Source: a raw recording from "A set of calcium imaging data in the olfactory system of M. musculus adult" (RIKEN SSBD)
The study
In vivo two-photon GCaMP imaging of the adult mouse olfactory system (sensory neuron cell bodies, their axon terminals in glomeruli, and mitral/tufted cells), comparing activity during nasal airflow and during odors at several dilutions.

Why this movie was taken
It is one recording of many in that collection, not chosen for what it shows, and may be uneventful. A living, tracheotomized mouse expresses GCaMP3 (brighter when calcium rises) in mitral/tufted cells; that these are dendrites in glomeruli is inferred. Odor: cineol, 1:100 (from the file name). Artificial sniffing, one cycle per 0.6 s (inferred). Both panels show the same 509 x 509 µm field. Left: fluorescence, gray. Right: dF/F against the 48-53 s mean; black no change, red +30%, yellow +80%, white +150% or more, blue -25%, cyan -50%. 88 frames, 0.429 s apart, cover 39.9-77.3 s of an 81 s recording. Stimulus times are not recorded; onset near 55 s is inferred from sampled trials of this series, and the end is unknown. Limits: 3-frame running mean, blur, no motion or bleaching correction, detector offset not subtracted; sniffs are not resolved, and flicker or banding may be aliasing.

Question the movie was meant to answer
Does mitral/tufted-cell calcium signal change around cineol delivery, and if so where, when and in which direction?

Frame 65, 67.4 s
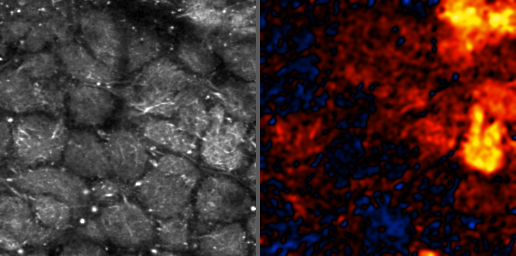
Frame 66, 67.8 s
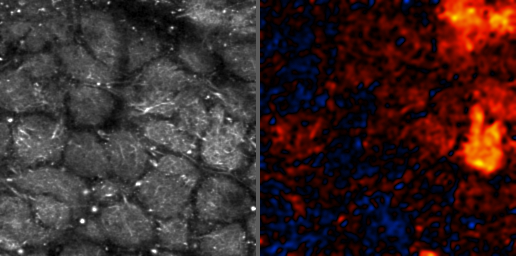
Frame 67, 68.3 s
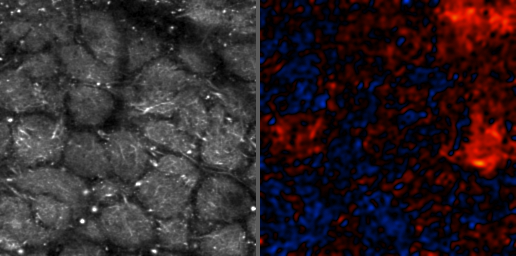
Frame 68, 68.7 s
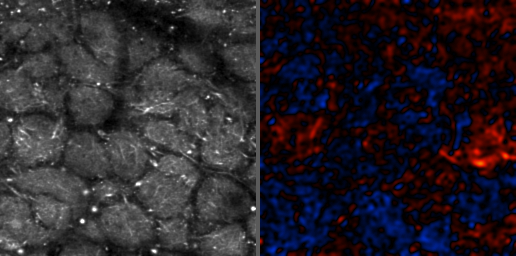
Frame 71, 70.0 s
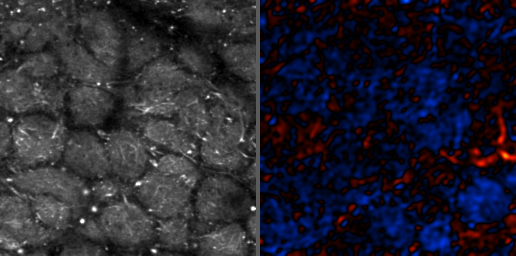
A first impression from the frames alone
A few connected border processes outlast the tufts, and two brighten again after the odor response collapses. Seen: from 68.7 to 70.0 s the leader's diffuse tuft signal empties while a narrow horizontal process and a process meeting it stay raised. The brightest point is near their junction. The notes measured one process rising again from about +20% to +40% by 69.6 s, then fading by about 72.6 s. The horizontal path spans roughly 100 µm or more and extends past the leader along the seam. Known: calcium clears more slowly from thick dendrites than from fine tufts because of their lower surface-to-volume ratio, but clearance alone cannot raise a signal. Inference: the connected shape suggests one or a few neurons, perhaps a tufted cell with a process along the glomerular border, firing on or rebounding when odor drive and its recruited inhibition end. The notes report prolonged activity at the same border in other trials, with weaker or no rebound. A small change in depth remains the main alternative.

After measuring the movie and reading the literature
Thin nerve processes light up when odor stops
When the cineol response in a mouse smell-relay glomerulus collapses, a thin process along its edge becomes brighter again for about three seconds, clearly in one recording and more weakly in two repeats, which fits a nerve cell firing when an odor ends but does not prove it.

Mitral and tufted cells carry odor signals out of the glomeruli of the olfactory bulb. What decides this case, a calcium-insensitive label, valve times and different odor durations, is not available.

During cineol the leading glomerulus fills with calcium signal, then falls to half near 68.0 s. The first reader saw thin border processes outlast the collapse and some brighten again. In the main movie this is real: 3 of 4 border segments rise. The edge process goes from +36 to +104% by 69.6 s while its surround falls from +31 to +2%; the riser goes from +30 to +47%; a left seam piece also rises, about 0.9 s earlier; the lower rim only decays in its raw trace. None of 1552 copies of the edge shape placed elsewhere matches it, though the shape was selected from these frames.

Averaging cannot produce this: undoing the 3-frame mean needs positive increments. Lateral drift shows no step. A slow depth drift exists, but it is complete before the collapse, and ten nearby puncta stay within -2.7 to +6.8%. 

Several measurements narrow the claim. Over whole segments the odor signal is larger than the rebound in all three trials; only the edge process's core in the main movie is brighter afterwards than in the odor frames sampled. So the processes may or may not respond during odor, because bright neuropil surrounds them. Both repeats show a smaller rise at 69.1 and 69.6 s when segments are chosen within each movie. With segments fixed from the main movie, 5 of 6 pieces fall in the top 4% of relocated shapes, while the edge piece in Cineol_6 does not (261 of 1587). Those trials lie in a slightly different plane, a possible but untested reason.

The interpretation is partly supported. A neuronal calcium rise after odor is the best explanation, about 80% for the main movie and 65% for offset-locking over three trials. It concerns one site under one odor. Connection of all pieces is not shown: a gap does not rebound, and only edge process and riser share late fluctuations. Rebound from inhibition and a tufted cell identity are untested; a late onset response is not excluded.

The record holds no paper text, and the source was not found. The nearest opened paper, PMC3578271, already reports odor-offset calcium transients and rebound firing in juxtaglomerular neurons at glomerular borders; PMC4219419 reports occasional mitral-cell off-responses. What remains as new is a small one: such a rise in thin processes presumed mitral/tufted, beside a strongly excited glomerulus.

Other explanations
1. Slow clearance from thick dendrites: enough for the lower rim's raw decay; not for junction, riser and left piece in the main movie, which rise. As the whole explanation, 4%.
2. Unmasking as bright neuropil fades: makes the processes visible, and cannot raise the junction core from 11 to 24 in the main movie. In the two repeats the core rises less, so unmasking plus clearance is a stronger rival there. About 7%.
3. Depth or local movement: a slow plane drift is real (about 0.17 of the between-trial difference) but reached by 62-65 s with no step at 67-72 s; nearby puncta are stable in the main movie. A local displacement is not strictly excluded. About 8%.
4. Late onset-locked response about 14 s after odor start: cannot be separated from offset, as timing is the same in all trials. About 8%.
5. Aliasing or spontaneous bursts: the main transient lasts about 3 s and coincides with collapse; the small later waves could be either. About 6%.
6. Noise or ROI selection: excluded for the main junction (0 of 1552), not fully for the Cineol_6 junction piece (261 of 1587). About 2% for the main movie.

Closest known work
- NEAREST: PMC3578271 (opened passages): two-photon calcium imaging in mouse juxtaglomerular neurons, including external tufted cells. OFF cells have a transient calcium rise at odor offset, verified with three durations; 3% of responders; 4 of 7 odor-inhibited neurons rebound above baseline after odor, varying between trials; ~80% of responding cells lie within 20 um of the border. Same: post-odor transient at a glomerular border. Differs: cell bodies, dyes, 2 s pulses, mixed cell types. LEFT AS NEW: only that thin processes, presumed mitral/tufted by the label, do this beside a strongly excited glomerulus.
- PMC4219419 (opened passages): mitral cells occasionally show off-responses; tufted cells have fast on/off kinetics.
- PMC6620393 (opened passages): external tufted cells burst on rebound in slices; a mechanism, not an odor result.
- PMC3610170 (opened passages): sniff bursts can cause apparent offset responses in awake mice; less likely if sniffing is artificial, as the record infers.
- PMC8059884 (opened passages): some glutamate signals return slowly after offset; no offset rise in the passages read.

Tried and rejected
- Field-wide pixel count as a test of offset specificity: uninformative.
- 'Brighter after odor than at any odor frame': withdrawn except for the junction core rows of the main movie in the frames printed.
- One connected neuron for all border pieces: not supported.
- Fully blind repeat: 5 of 6 pieces, not 6 of 6.
- My colour-panel decoding under-reads (peak 24 vs 64%); used only for direction.
- Burst waves as a repeated finding: not claimed, since Cineol_6 has no second junction or riser peak by the same detector.

